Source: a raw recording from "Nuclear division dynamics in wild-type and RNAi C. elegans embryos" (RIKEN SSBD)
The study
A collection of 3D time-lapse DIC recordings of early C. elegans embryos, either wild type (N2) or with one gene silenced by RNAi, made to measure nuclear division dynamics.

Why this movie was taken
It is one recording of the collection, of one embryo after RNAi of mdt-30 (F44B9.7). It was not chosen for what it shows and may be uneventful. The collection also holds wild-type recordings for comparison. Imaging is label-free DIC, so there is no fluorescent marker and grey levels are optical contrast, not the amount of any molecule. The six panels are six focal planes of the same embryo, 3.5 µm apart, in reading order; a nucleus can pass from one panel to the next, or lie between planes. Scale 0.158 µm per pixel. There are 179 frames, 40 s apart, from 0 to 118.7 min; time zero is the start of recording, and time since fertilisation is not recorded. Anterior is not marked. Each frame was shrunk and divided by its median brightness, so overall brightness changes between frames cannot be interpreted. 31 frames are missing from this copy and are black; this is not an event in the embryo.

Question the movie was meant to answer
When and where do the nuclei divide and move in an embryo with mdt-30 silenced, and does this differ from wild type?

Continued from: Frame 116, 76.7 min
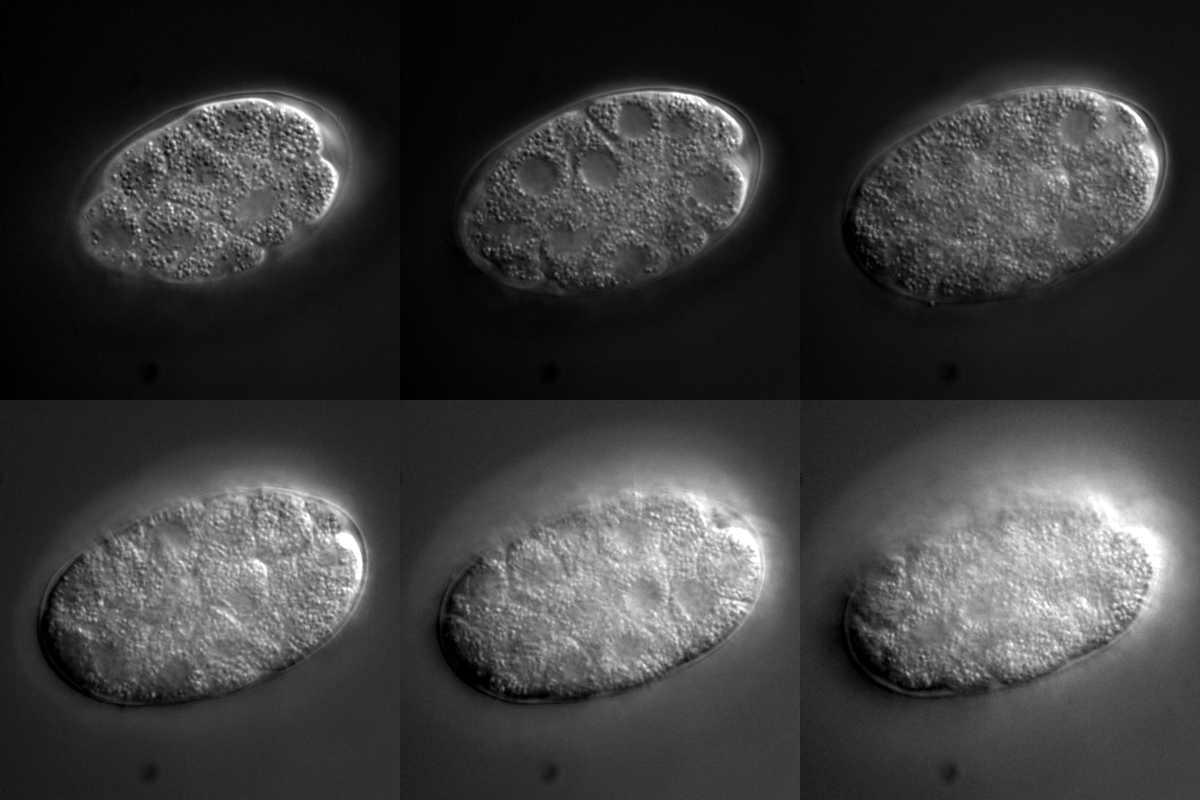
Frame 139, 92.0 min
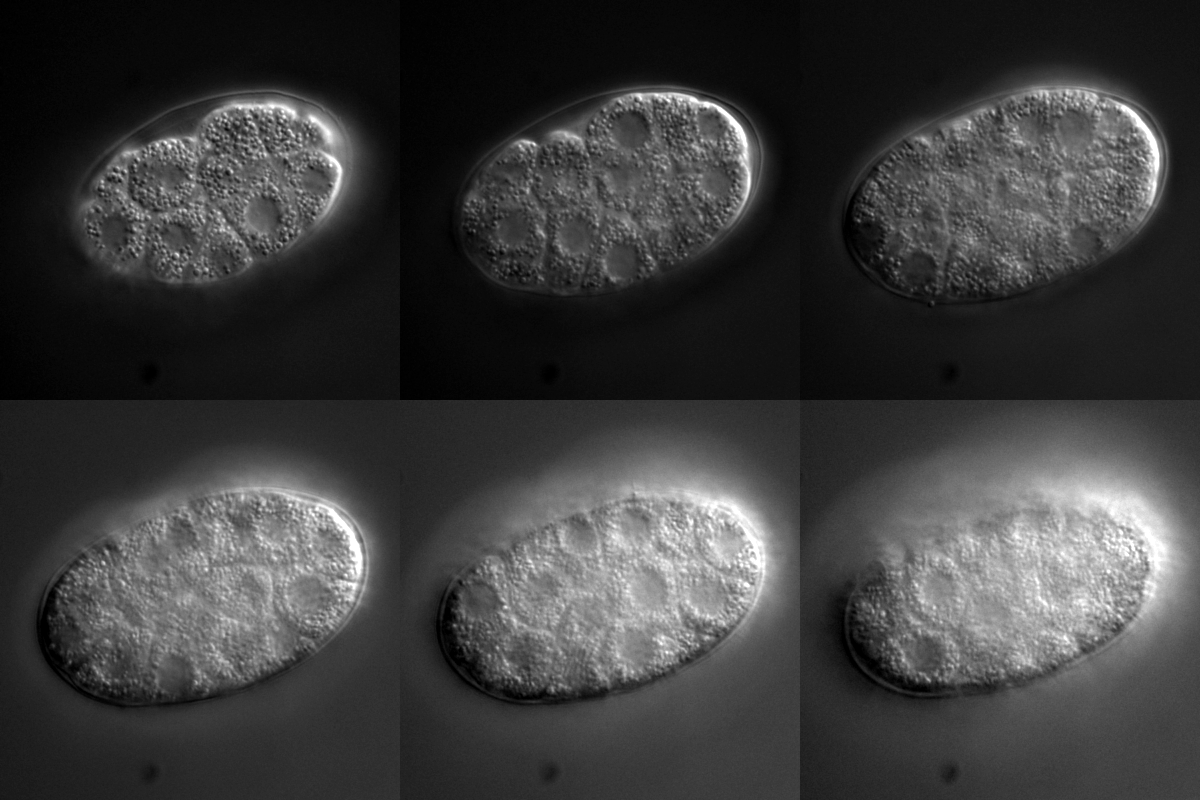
The presumptive MS daughters have now divided, while the AB cells and presumptive E daughters stay in interphase. The MS pair, side by side in the second plane, enlarges and is still distinct at 86.7 min. By 89.4 min a broad granule-poor zone replaces both nuclei, consistent with mitosis. By 92.0 min new boundaries and two small surface bulges appear there, and a nucleus-like smooth area lies in the first plane. The spindle poles are not resolved in this contrast, so not all four daughters can be traced. MS-to-MS-daughter timing, about 24 min, matches published wild type (22–24 min; PMC4152275).

AB nuclei rebuild after their last round and are large and round through the deep planes, with no clear re-entry into mitosis.

The E pair's nuclei remain intact and in nearly the same planes. In wild type, zygotic endoderm genes lengthen this cycle, and embryos that fail to make gut divide their E daughters early (PMC4152275). The E pair's delay therefore argues against loss of endoderm control, if the identities are right. Ingression is not evident, but it may lie ahead or be hidden by the view.

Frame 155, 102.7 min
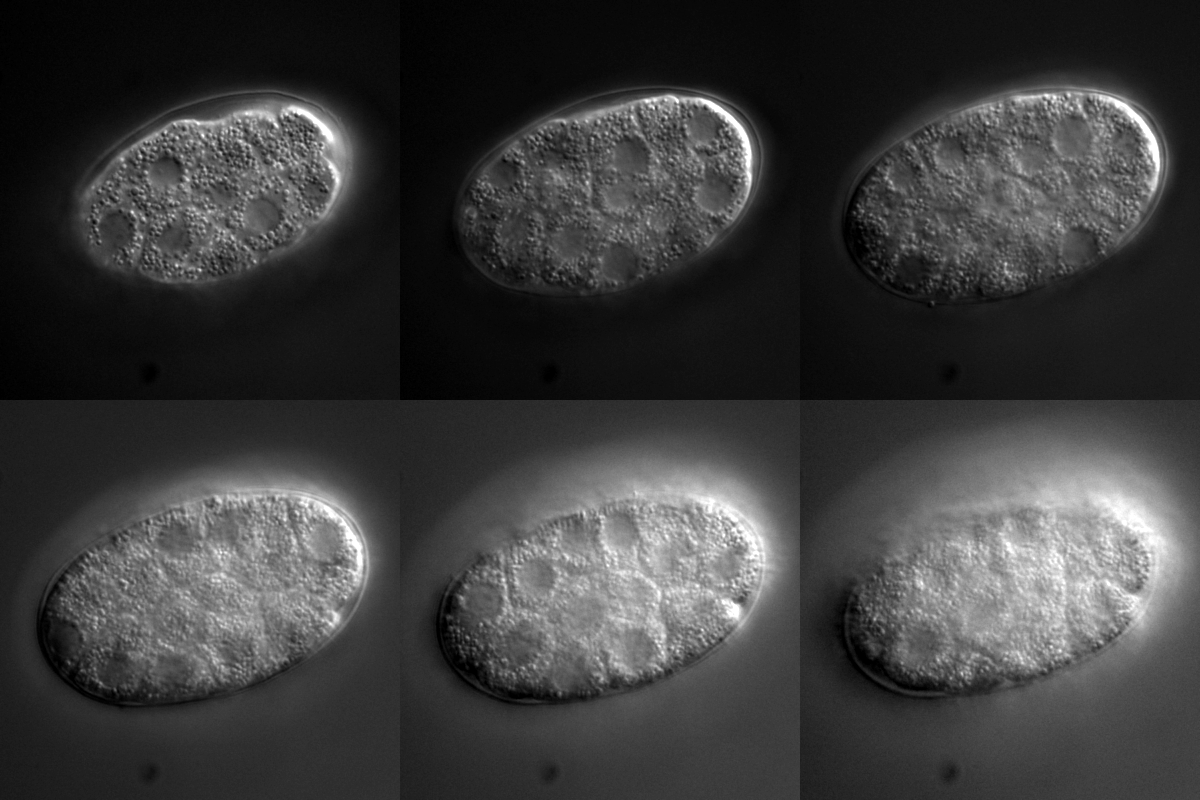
The presumptive MS granddaughters settle into interphase, while a few deep posterior cells, most likely C's daughters, enter mitosis. The two small surface bulges seen beside the MS division at 92.0 min shrink and merge into the surface by 95.4 min, and small round nuclei become clear near there. This fits nuclear reassembly, cortical relaxation and renewed adhesion after cytokinesis.

In the deep posterior, the two nuclei assigned to C's daughters are visible to about 96 min and have lost their outlines by 100 min. A cleft then indents the surface near the posterior end from 101.4 min, consistent with mitotic rounding and furrowing. Missing frames hide breakdown itself. The AB cells do not take part: their shallow nuclei and several in the deep planes remain large and round at 102.7 min, about 27 min after their last cleavage. In wild-type recordings the AB cells have already cleaved again after 23–25 min.

The nuclei assigned to the E pair also stay intact. The one in the second plane moves about 3 µm further from the nearby surface, which could be the first sign of internalisation but could equally be movement within its cell.

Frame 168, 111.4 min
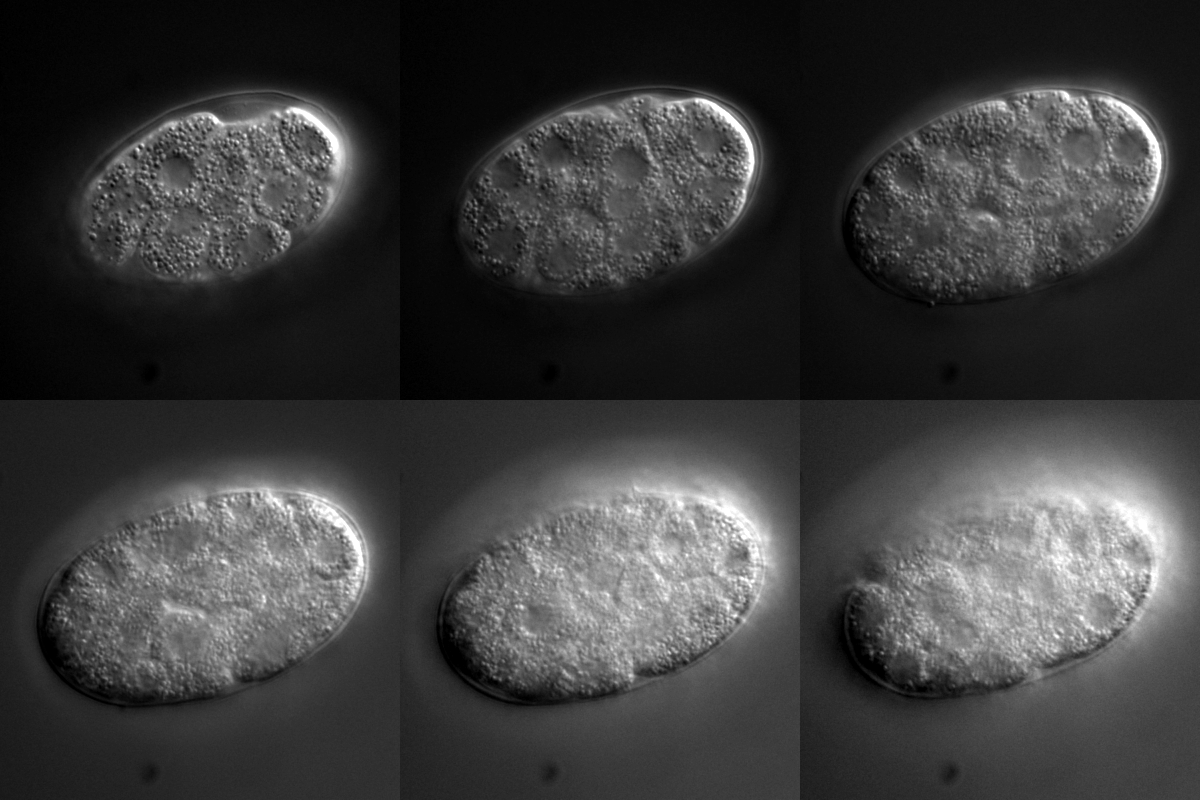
The AB cells at last re-enter mitosis together, most likely all sixteen. Nuclei in the shallowest and deeper planes are still sharp at 104–105.4 min; from about 107 min several fade, and by 111.4 min rounded cells with indistinct centres occupy part of the shallowest plane. In the fourth and fifth planes a notch cuts the surface, and a sharp internal edge appears centrally in the third and fourth. Mitotic rounding and furrowing explain this best; the edge may be a dividing cell pulling away from its neighbours.

This round comes about 36 min after the previous one. Wild type also slows here, but three wild-type recordings take only 23–25 min. This embryo's preceding AB cycle, 20 min, was at the slow end of normal, and scaling by that pace would predict only 27–31 min. The AB cycle is therefore lengthened at this stage; loss of Mediator-dependent zygotic transcription could be the cause, but so could a drop in temperature or general ill health.

A group of large nuclei in the second and third planes, including the presumptive E pair, sits out this division. The nearby outer dent sharpens as the more anterior of the pair lies further from the surface. That could be early ingression, but pushing by rounding neighbours is equally plausible.

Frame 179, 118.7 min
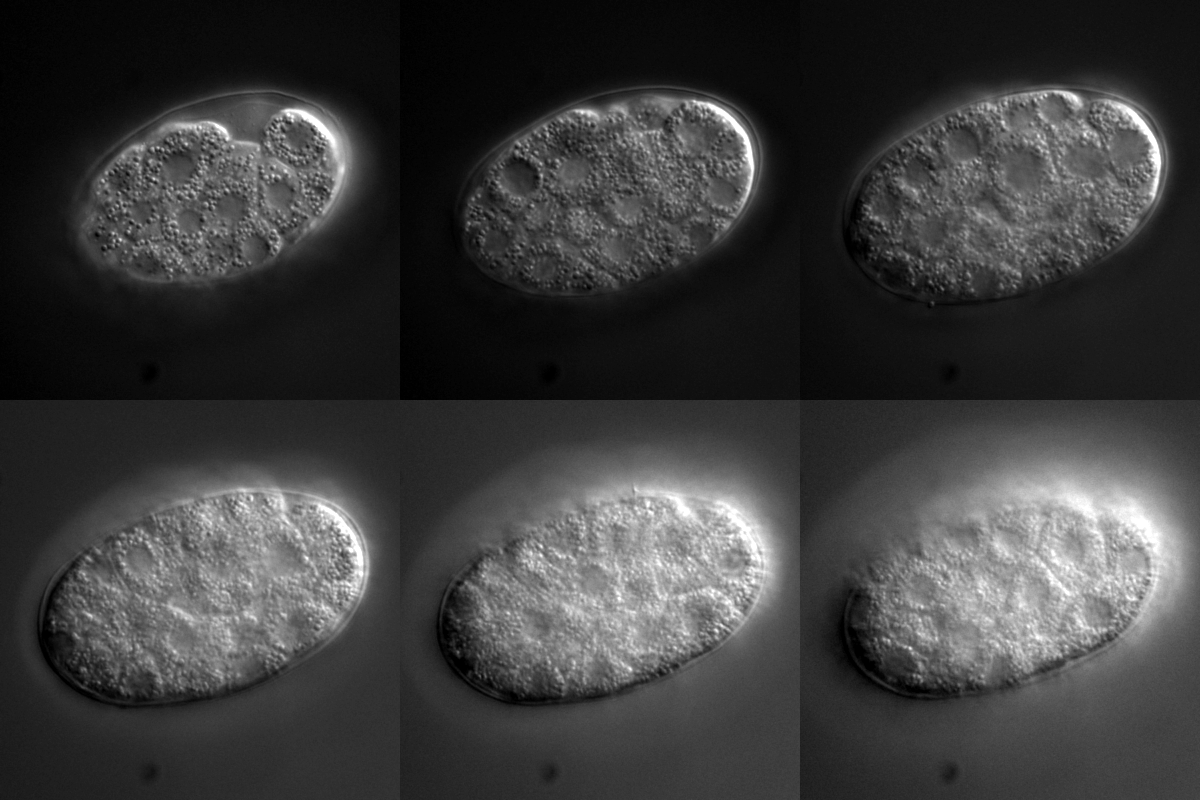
The AB descendants are finishing their division and returning to interphase as small daughter cells, probably taking the AB lineage to about thirty-two cells. Between 111.4 and 114.7 min, small nuclei appear where the rounded shallow cells had indistinct centres, and they sharpen by 118.7 min. The internal edge softens and the lower-surface notch largely closes, consistent with cortical relaxation and renewed adhesion after cytokinesis.

On the opposite surface, a gap widens under the eggshell as one end cell rounds up around an intact nucleus. Beside it both presumptive E nuclei sink: one passes from the second plane into the third, the other from the third toward the fourth, while the latter also moves about 4 µm away from the surface. In wild type, apical myosin pulls the E daughters inward while neighbours cover them. Two nuclei moving in together beneath a surface gap strengthens the case for early ingression, but E identity and internalisation remain unproven.

The presumptive E pair has not divided more than 50 min after E divided and nearly 30 min after the MS daughters. Published wild type takes about 42 and 19 min (PMC4152275), so the E cycle, like the last AB cycle, looks long. Division order remains wild-type-like, but with one embryo the cause of this slowing cannot be assigned to *mdt-30*.

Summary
The embryo divides by lineage-specific clocks. Spindles and cortical forces set the division planes, and the eggshell and cell contacts help arrange the daughters. The zygote lost its pronuclear envelopes by about 2 min and cleaved unequally by 6.7 min. AB divided at about 21–24 min and P1 at 24–25 min, giving the four-cell diamond. The AB daughters entered mitosis at about 34 min and separated along the depth axis with a chiral skew by 41 min. EMS divided at about 43–45 min and P2 at about 46.7 min, placing P3 beside E and C on the dorsal side. Around 47–54 min the cells turned about the long axis, bringing MS to the shallow side.

Three further, largely synchronous AB rounds cleaved at about 55, 75 and 111 min, probably reaching about 32 AB cells. MS and E divided within minutes of each other at about 63–67 min, C at about 66–69 min, P3 probably at about 75 min, and the MS daughters at about 88–91 min. The presumptive E pair had not divided by 118.7 min, and both of its nuclei moved inward.

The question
The movie answers it partly. Divisions to the eight-cell stage can be timed and placed well; later rounds can be timed as groups, but missing frames, blurred deep planes and unlabelled cells prevent complete lineage tracing.

Order, asymmetry and division axes resemble wild type. Successive AB cleavage intervals here are 16.0, 16.3, 17.7, 20.0 and 35.7 min. Three wild-type recordings give 13–15, 13–14, 14–16, 16–17 and 23–25 min; a fourth gives 16.0, 18.0, 17.4 and 21.3 min and ends before the next round completes. The first four intervals are therefore at the slow end of normal. The last, from about sixteen to thirty-two AB cells, is longer than the complete controls and longer than a uniformly slow pace predicts. The E pair also outlasts its published 42 min cycle (PMC4152275). This is a possible late, stage-specific slowing, as expected if zygotic transcription is impaired, but there is one embryo, temperature is not recorded, and there is no evidence of how strongly *mdt-30* was silenced.

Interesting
1. The last AB round came 36 min after the previous one, against 23–25 min in wild type. The measurement is fairly secure, because shallow AB nuclei can be followed intact from about 78 to 107 min. Weak zygotic transcription, a checkpoint, cooling or light damage could cause it. More *mdt-30* RNAi embryos filmed beside controls at one temperature, with a histone marker and a zygotic reporter, would test it.

2. Both presumptive E nuclei sank at the end, each by up to one 3.5 µm plane, while a gap opened under the eggshell; one had drifted inward since about 92 min. This could be E ingression with endoderm control preserved, but mitotic neighbours could also push them. Confidence is low to moderate. An *end-1* or *end-3* reporter with membrane and myosin markers would test it.

3. At 22.0 min, AB's boundary already crossed the deeper planes while the shallow planes showed only a notch. One-sided ring closure seems likely, as known in worm zygotes; an oblique furrow or focus could contribute. Confidence is moderate. Fast volumetric imaging of myosin and membrane, with the embryo mounted in different orientations, would test it.

